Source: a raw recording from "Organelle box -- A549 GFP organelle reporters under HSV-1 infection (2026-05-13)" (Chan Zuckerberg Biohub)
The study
Live human lung adenocarcinoma cells (A549), each well carrying one of eight GFP-tagged organelle markers, were left uninfected or infected with mCherry-tagged herpes simplex virus 1 (HSV-1) at MOI 3 and imaged every 3 h on a spinning-disk confocal.

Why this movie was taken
It is one of 9 uninfected control fields (well D5) for the RAB11A marker, to compare with 16 infected fields (well C5). It was not chosen for what it shows, and fields of one well may overlap. Four panels show one field: top left, GFP-RAB11A (recycling endosomes), a maximum projection that may not span the cells' whole depth; top right, label-free phase, one plane; bottom left, the virus's mCherry channel, one plane; bottom right, Hoechst (DNA), one plane. There are only 8 frames, at 0, 3, 6, 9, 12, 15, 18 and 21 h after virus was added to the infected wells; cells can move, divide or detach unseen between frames. Scale 0.352 µm per pixel. Fluorescence is reduced in size, with fixed contrast and gamma 0.7; the brightest parts can saturate. Bleaching, drift and focus are uncorrected.

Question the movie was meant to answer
Without infection, do the RAB11A signal, the cells and their nuclei change over 21 h, and if so how?

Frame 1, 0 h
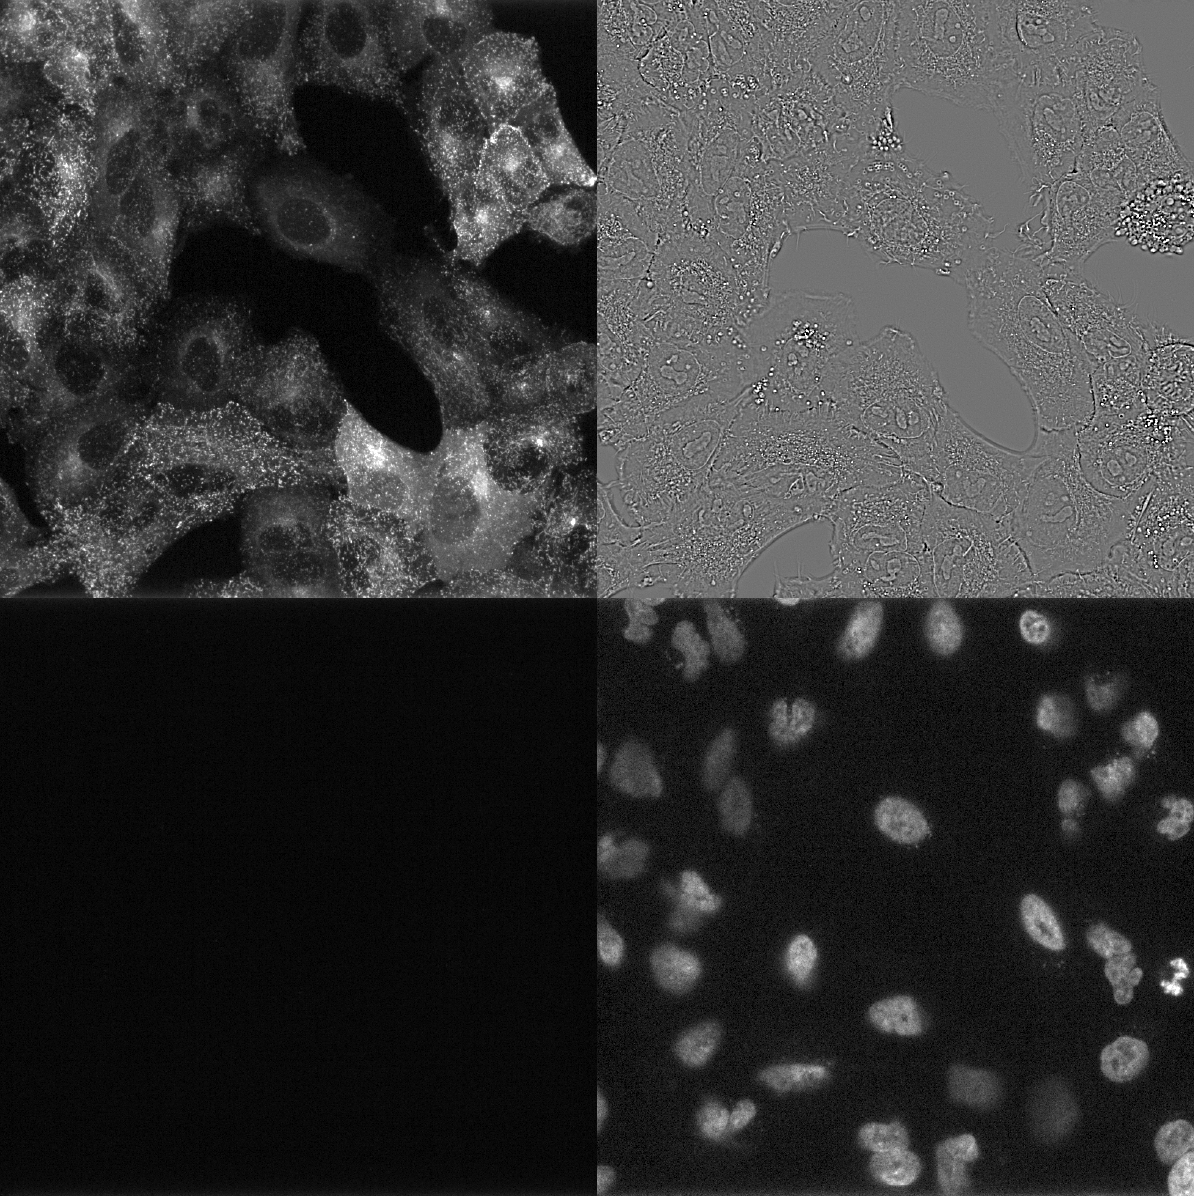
These A549 cells, derived from human lung adenocarcinoma, form an incomplete epithelial sheet in which each cell recycles internalised membrane through endosomes carrying RAB11A. In its GTP-bound state, this small GTPase sits on recycling endosomes and recruits effectors and motors that return receptors and adhesion proteins to the surface; GDP-bound RAB11A can be held in the cytosol by GDI. In other work, RAB11-dependent membranes have been implicated in HSV-1 envelopment, so this uninfected field asks how much the compartment drifts without virus.

At the start, the system looks active but heterogeneous. Many cells carry peripheral RAB11A puncta, and several gather a bright cluster beside the nucleus, probably the pericentrosomal recycling compartment. Others show mostly diffuse signal, which may reflect lower membrane loading or different expression. Cells border open gaps with broad, spread edges, leaving room to migrate. The mCherry channel is empty, as expected without virus.

Most nuclei are in interphase, but several are lobed or paired, consistent with the irregular nuclei of a cancer line. Near the right edge, a rounded cell holds compact, intensely Hoechst-stained DNA, most likely mitotic chromosomes, although fragmenting apoptotic chromatin is possible. Above it, a heavily granular, vacuole-filled cell appears stressed, so some damage predates the time course.

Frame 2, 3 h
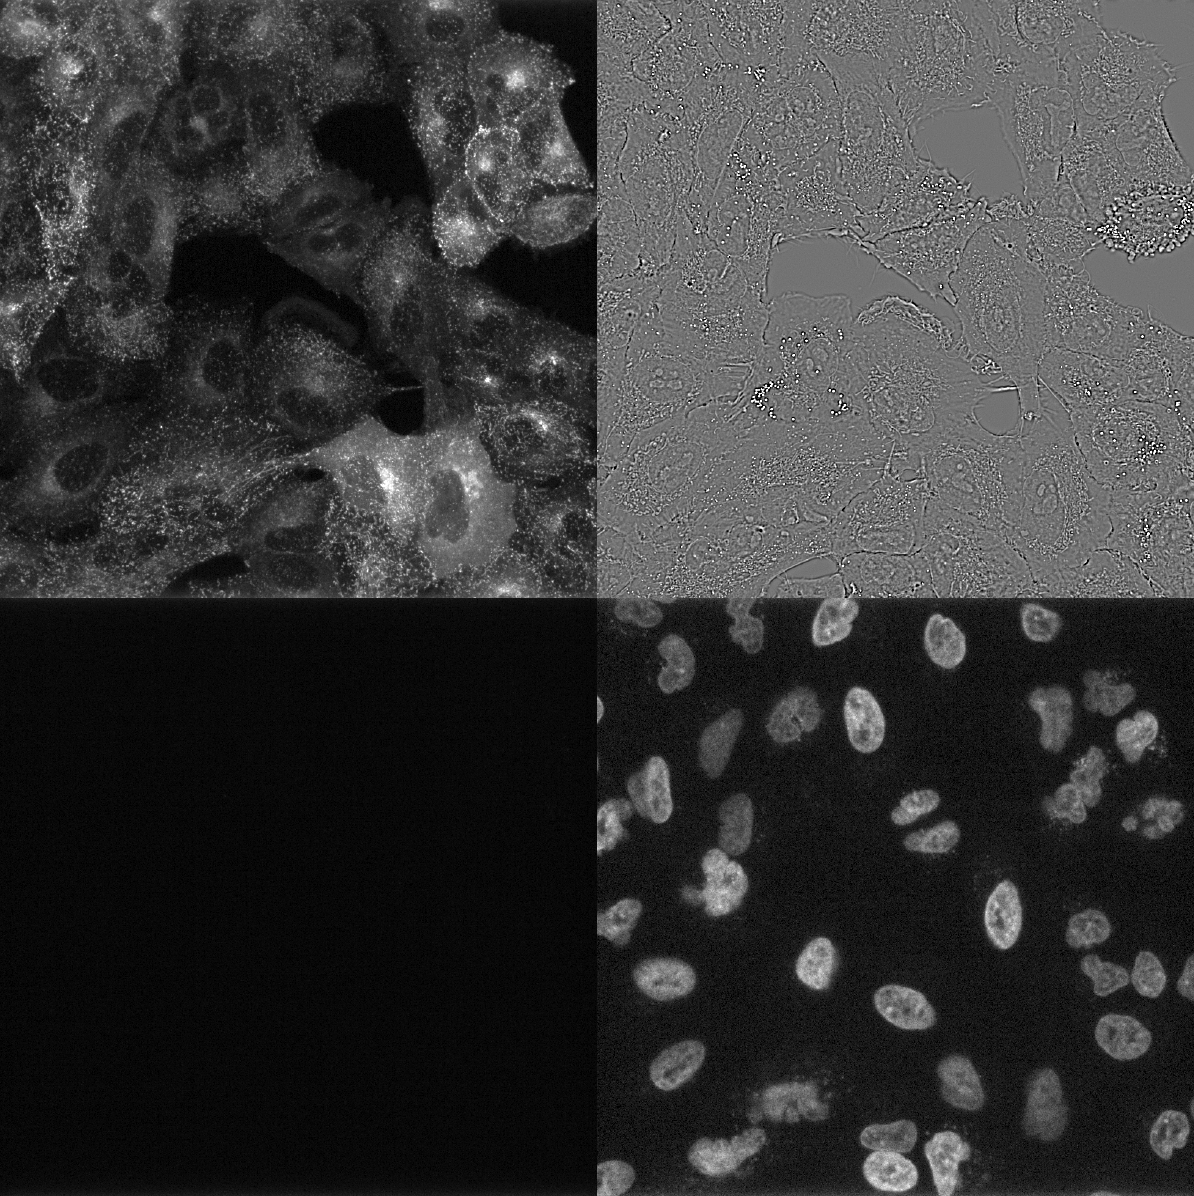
The sheet is migrating into its gaps and still proliferating, as expected of uninfected A549 cells. Border cells push into the free space: one throws up a curved, ruffled edge with little RAB11A, probably an actin-driven lamellipodium, and its neighbours advance until the long central gap is reduced to separate pockets. Straight fibres across the smallest pocket are probably retraction fibres.

The dim, diffusely labelled cell between the gaps had one large nucleus; two smaller, parallel nuclei now occupy its place, most simply explained by an unseen mitosis, though incomplete cytokinesis cannot be excluded. At the right edge, the condensed chromosomes are gone and two interphase nuclei lie nearby, favouring mitosis over apoptosis there. The vacuole-filled cell persists, still attached.

RAB11A keeps its peripheral puncta and juxtanuclear clusters, so recycling compartments are maintained while cells move. The crisper Hoechst texture probably reflects focus, not chromatin remodelling.

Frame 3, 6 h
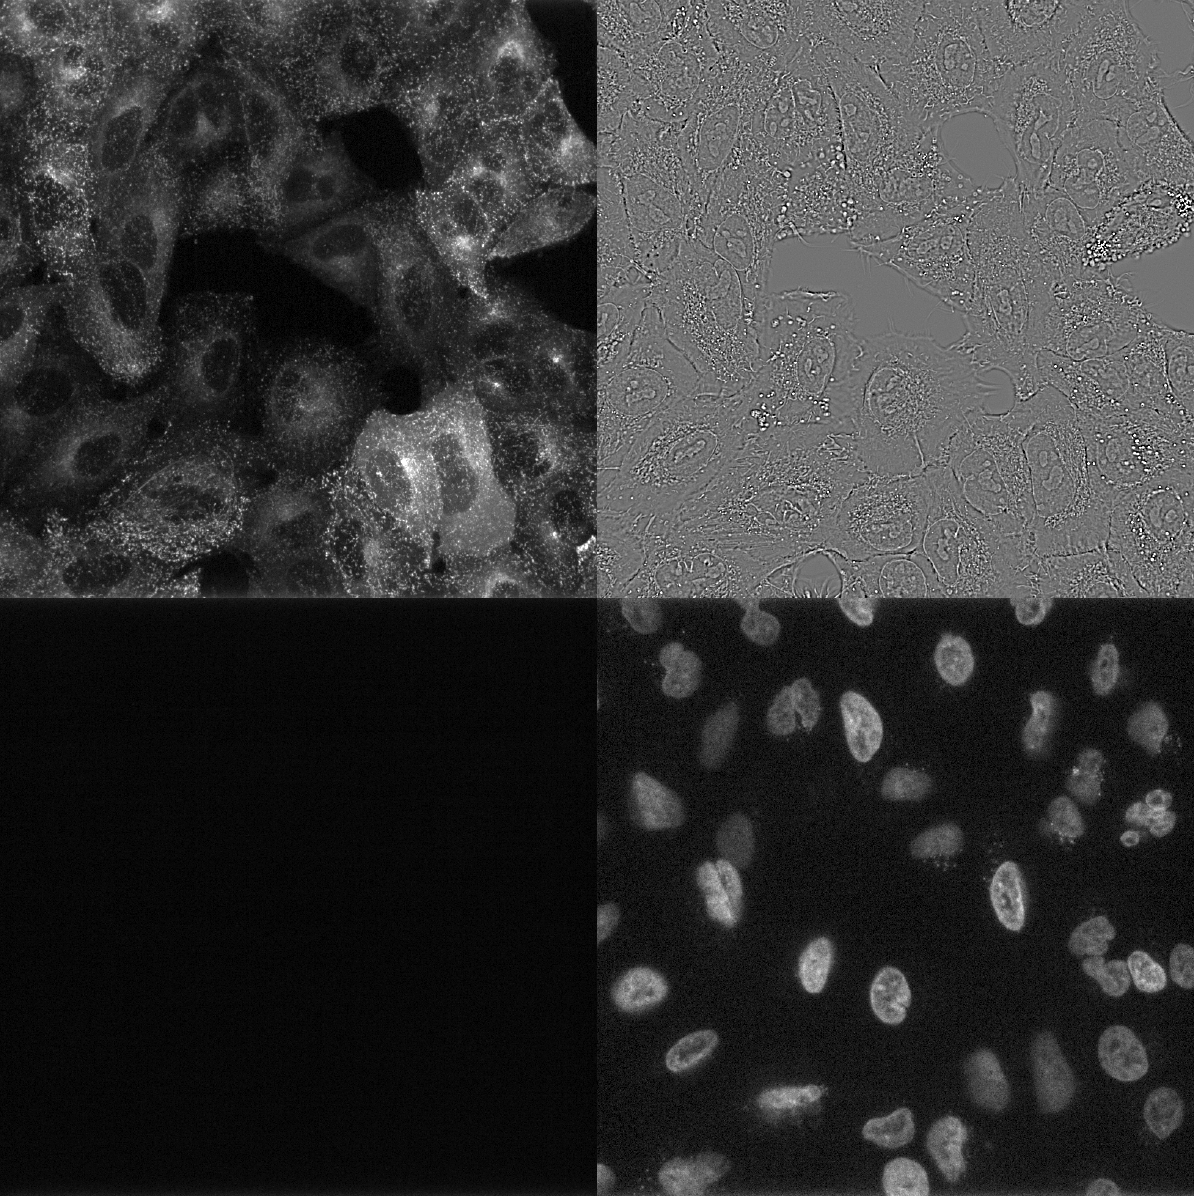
The sheet keeps remodelling, but its edges don't simply advance: retreat in one place balances advance in another, so the total open area hardly changes. The upper gap shrinks by about a third to a small oval, while the ruffled cell beside the central gap loses its curved ruffle and that gap reopens by roughly two thirds, so its lamellipodium was transient. The neighbour to its left keeps the broad front it already had at 0 h.

The paired nuclei between the gaps have moved apart, and each now appears to occupy its own cell body, favouring completed cytokinesis. The vacuole-filled cell has elongated and flattened rather than detaching, despite its multilobed nucleus, possibly with micronuclei. It still adheres, which fits stress but says little about whether it will survive.

Below a bilobed nucleus, a bordered territory facing the central gap holds granules and RAB11A around a central cluster but shows no nucleus, as at 0 and 3 h. It is probably a nucleus-free cell fragment, or a thin extension of a neighbour. Refractile droplets now line its borders, suggesting that it is deteriorating.

RAB11A retains its puncta and clusters, though their arrangement shifts. In the cell with the bilobed nucleus, a cluster sits in the nuclear cleft, where the centrosome probably lies, supporting a pericentrosomal recycling compartment.

Hoechst specks beside several nuclei may be mitochondrial DNA or dye in lysosomes.

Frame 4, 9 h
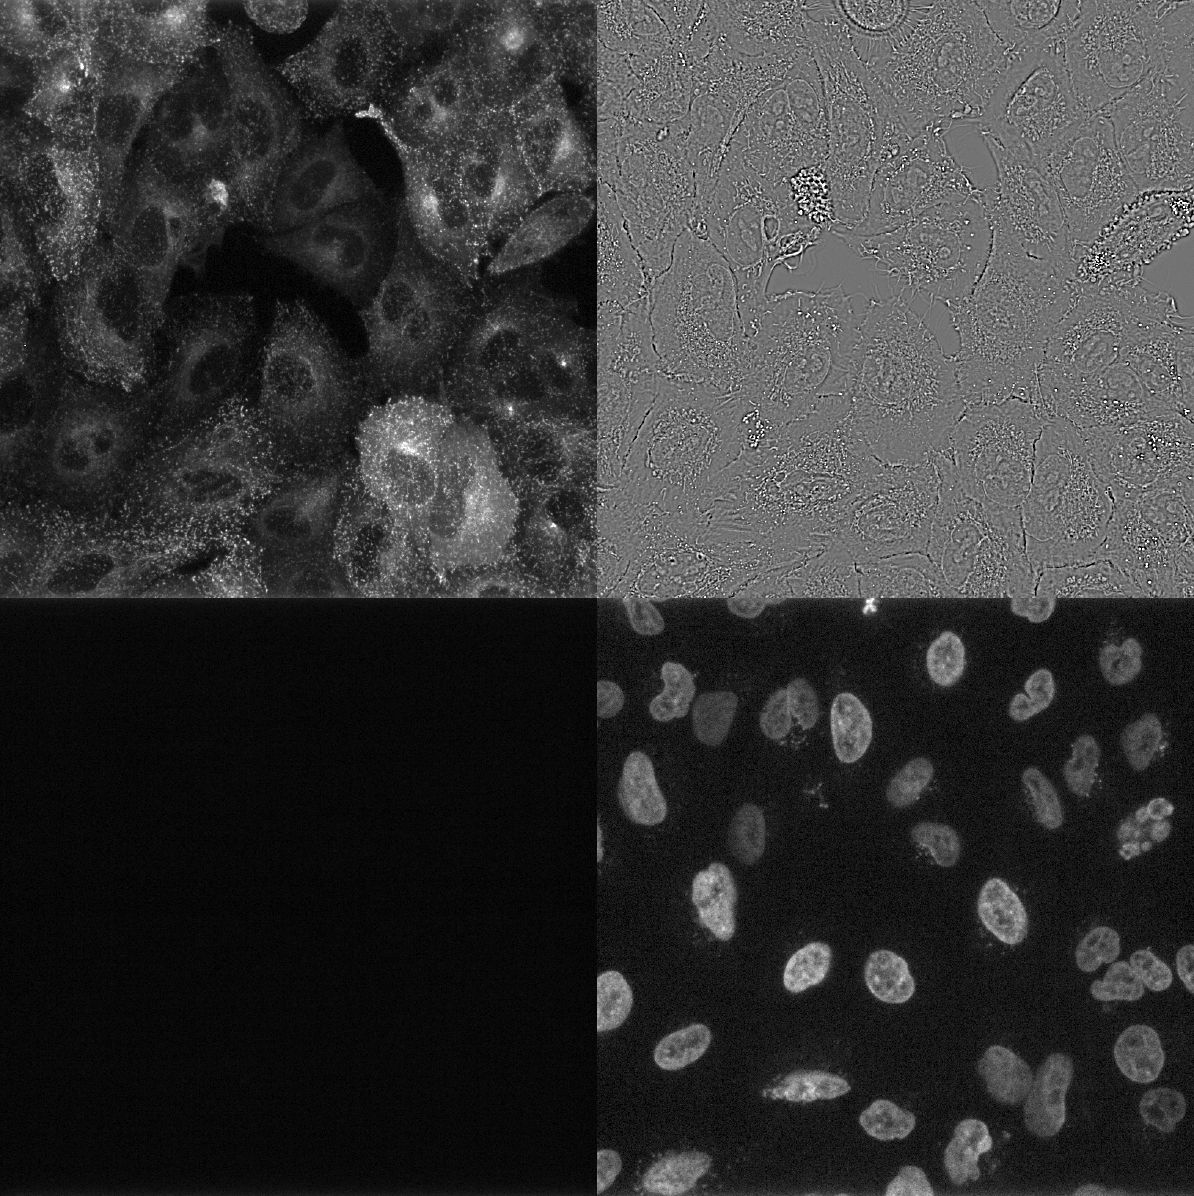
The uninfected sheet is dividing and closing its gaps, whose open area falls by more than half in 3 h. At the top edge a cell with an interphase nucleus at 6 h has rounded up, ringed by retraction fibres and holding compact, bright chromatin. This is most likely mitosis before anaphase; apoptosis is less likely given the smooth outline. Its visible part shows dispersed RAB11A without an obvious cluster, as expected if recycling membranes scatter in mitosis.

Migrating cells have sealed the small pocket below the central gap and filled the upper-right corner, while the upper gap has narrowed to a crescent. At its upper end, RAB11A brightens in a narrow projection, probably membrane concentrated in a retracting tail.

The nucleus-free territory below the bilobed nucleus has collapsed into a dense granular mass with intense RAB11A and a few Hoechst specks, and neighbours are spreading over its former area. Because it showed no nucleus from the start, this is most simply a cell fragment contracting and packing its membranes together, rather than a whole cell dying in place. Its specks, outside any nucleus, may be mitochondrial DNA or lysosomal dye brought together by the contraction.

The vacuole-filled cell remains attached though its nucleus is more visibly multilobed, so damage occurs here without virus. Elsewhere, RAB11A puncta and clusters persist.

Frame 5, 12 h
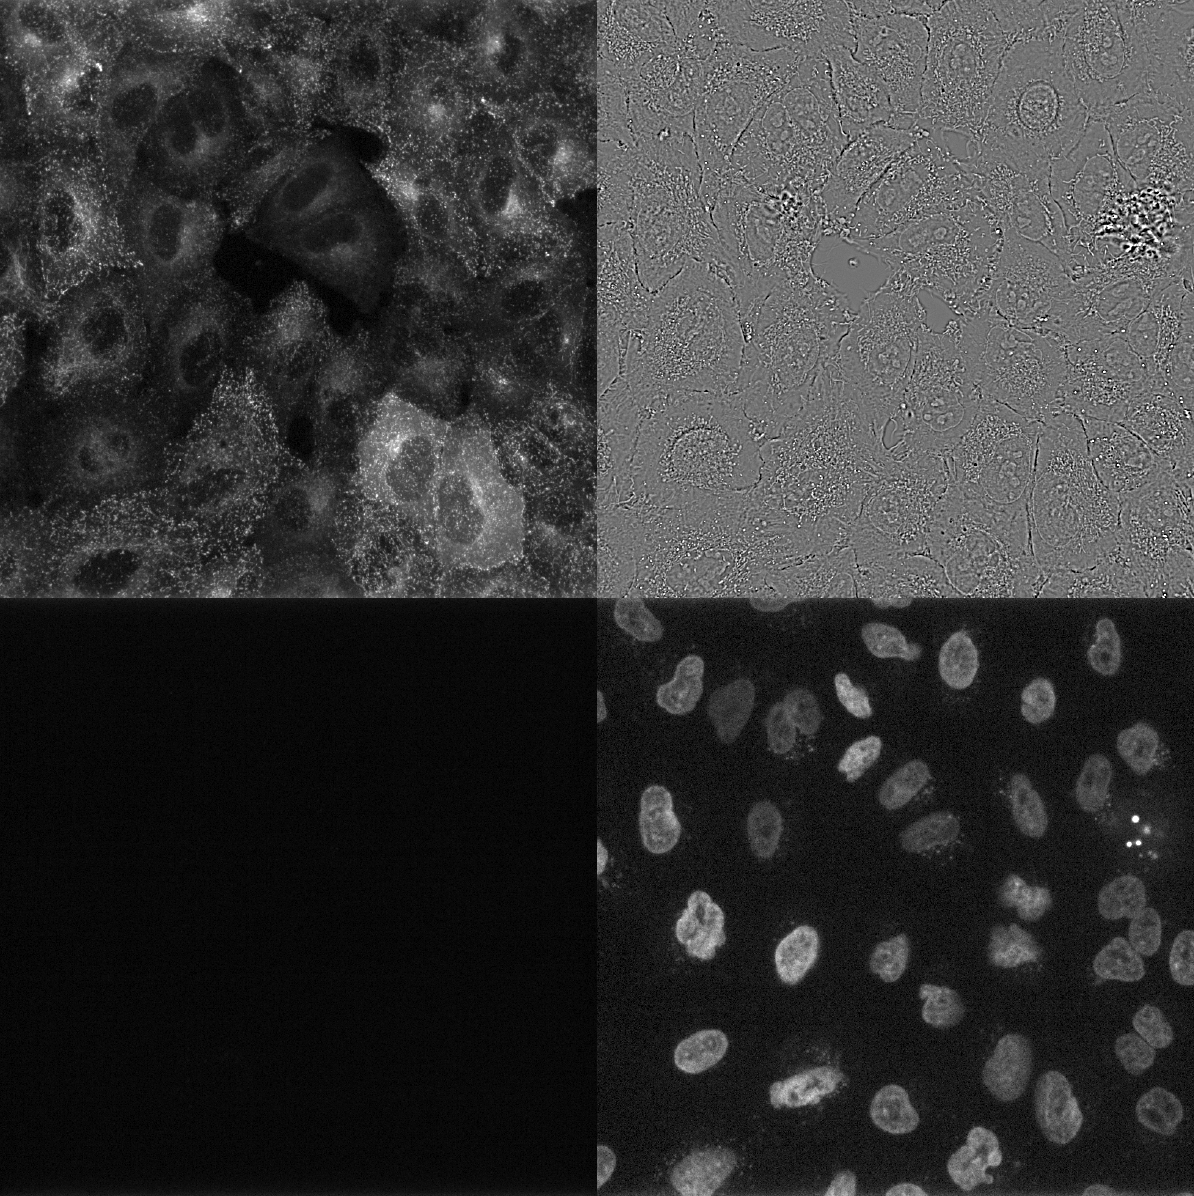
The uninfected sheet divides in a burst. Four interphase nuclei from 9 h, including the two large ones flanking the lower end of the central gap, have each probably been replaced by a pair of smaller nuclei, some crumpled as if re-forming after mitosis. The rounded top-edge cell has lost its condensed chromatin, and a smaller nucleus nearby is probably one of its daughters, supporting mitosis.

The vacuole-filled cell has died. Its body is a contracted, blebbed mass without its former RAB11A outline, and its multilobed nucleus is reduced to a few intensely condensed Hoechst balls. Apoptosis with late membrane leakage is likely, here without virus. Neighbours' RAB11A puncta already occupy its place, so the sheet has probably spread beneath the remains and lifted them.

Neighbouring cells narrow the remaining gaps further as the two dim sister cells spread. The granular mass looks smaller and loses its bright RAB11A, favouring debris that is being degraded or shed. Puncta persist, but the brightest juxtanuclear clusters continue to weaken, now standing about a quarter less above their surroundings than at 0 h. Dispersal, cell spreading, focus or bleaching could each contribute.

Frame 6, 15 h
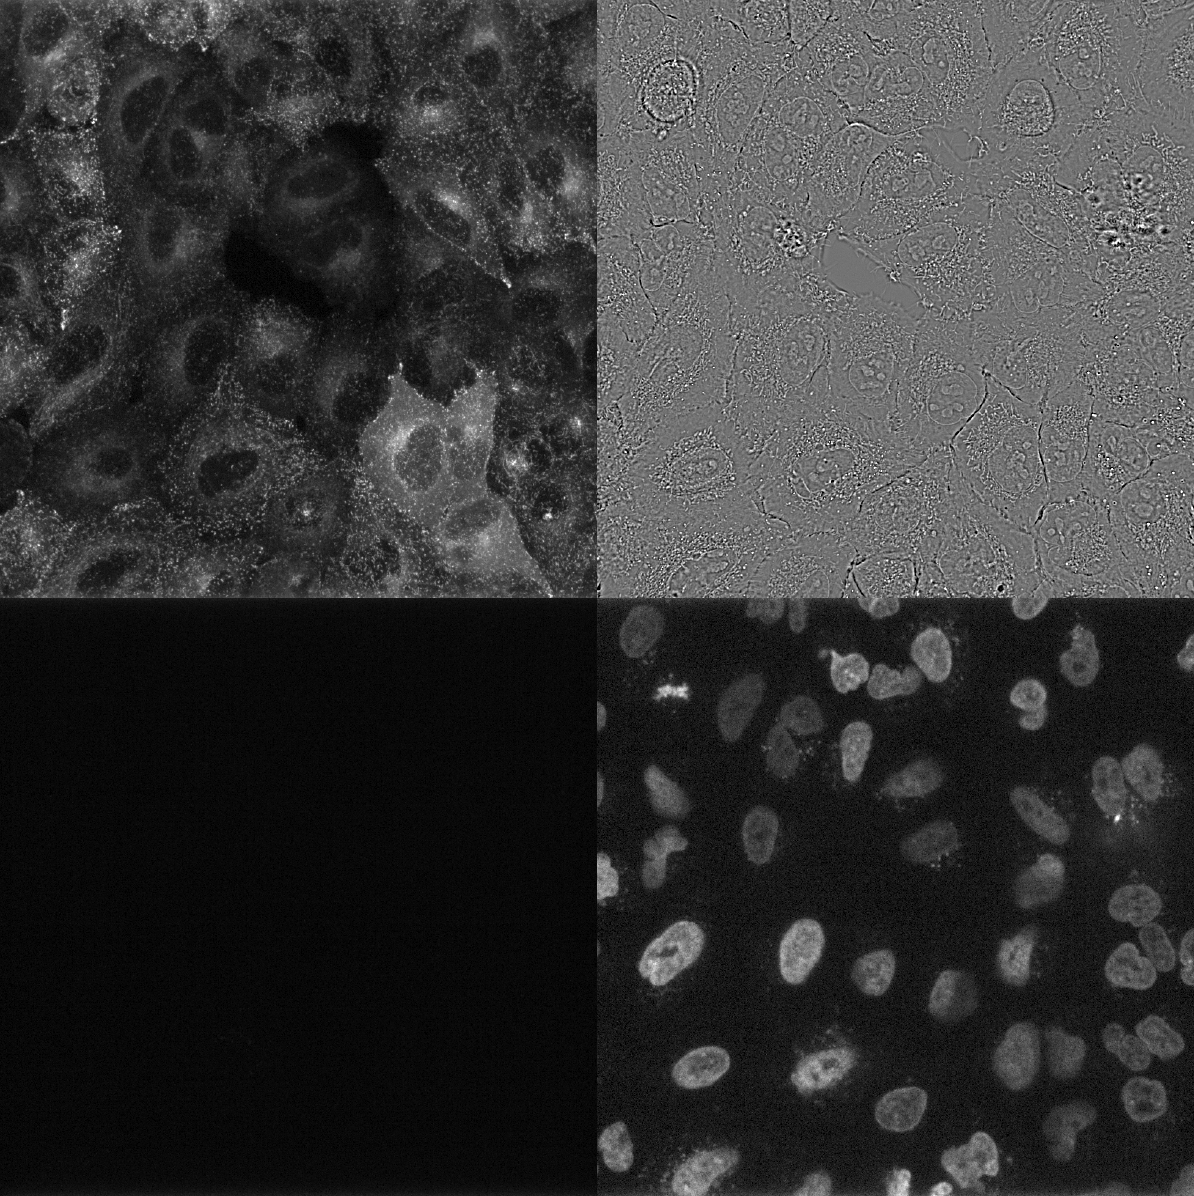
The uninfected sheet keeps cycling while gap closure nearly stalls. Near the top left, a cell whose notched nucleus was in interphase at 12 h has rounded up, its chromosomes aligned in a compact, edge-on plate. This is metaphase, the clearest mitosis so far. Its RAB11A is spread as puncta with no single cluster, consistent with the dispersal suggested at 9 h; in HeLa cells the RAB11 effector FIP3 is likewise diffuse and cytosolic at metaphase and returns to the centrosomal compartment at anaphase (PMC3310825). Below it, two smaller nuclei replace a long one, and in the strongly RAB11A-labelled pair one nucleus has given way to two, making three bright cells. Both are probably unseen divisions, and the bright daughters suggest RAB11A level is passed on. Beside the central gap, the crumpled nuclei have smoothed, which supports post-mitotic re-formation.

The dead cell's mass looks looser and its DNA balls are no longer distinct, but a diffuse Hoechst haze remains there, so the debris may simply have risen out of the imaged plane. Two neighbouring nuclei now lie close together beside it, possibly as those cells cover the site or engulf remnants.

The two parts of the central gap have merged into one band about 40 µm long, with little loss of area, and the upper gap widens slightly. RAB11A clusters still sit beside many nuclei, but the brightest are, if anything, weaker than at 12 h.

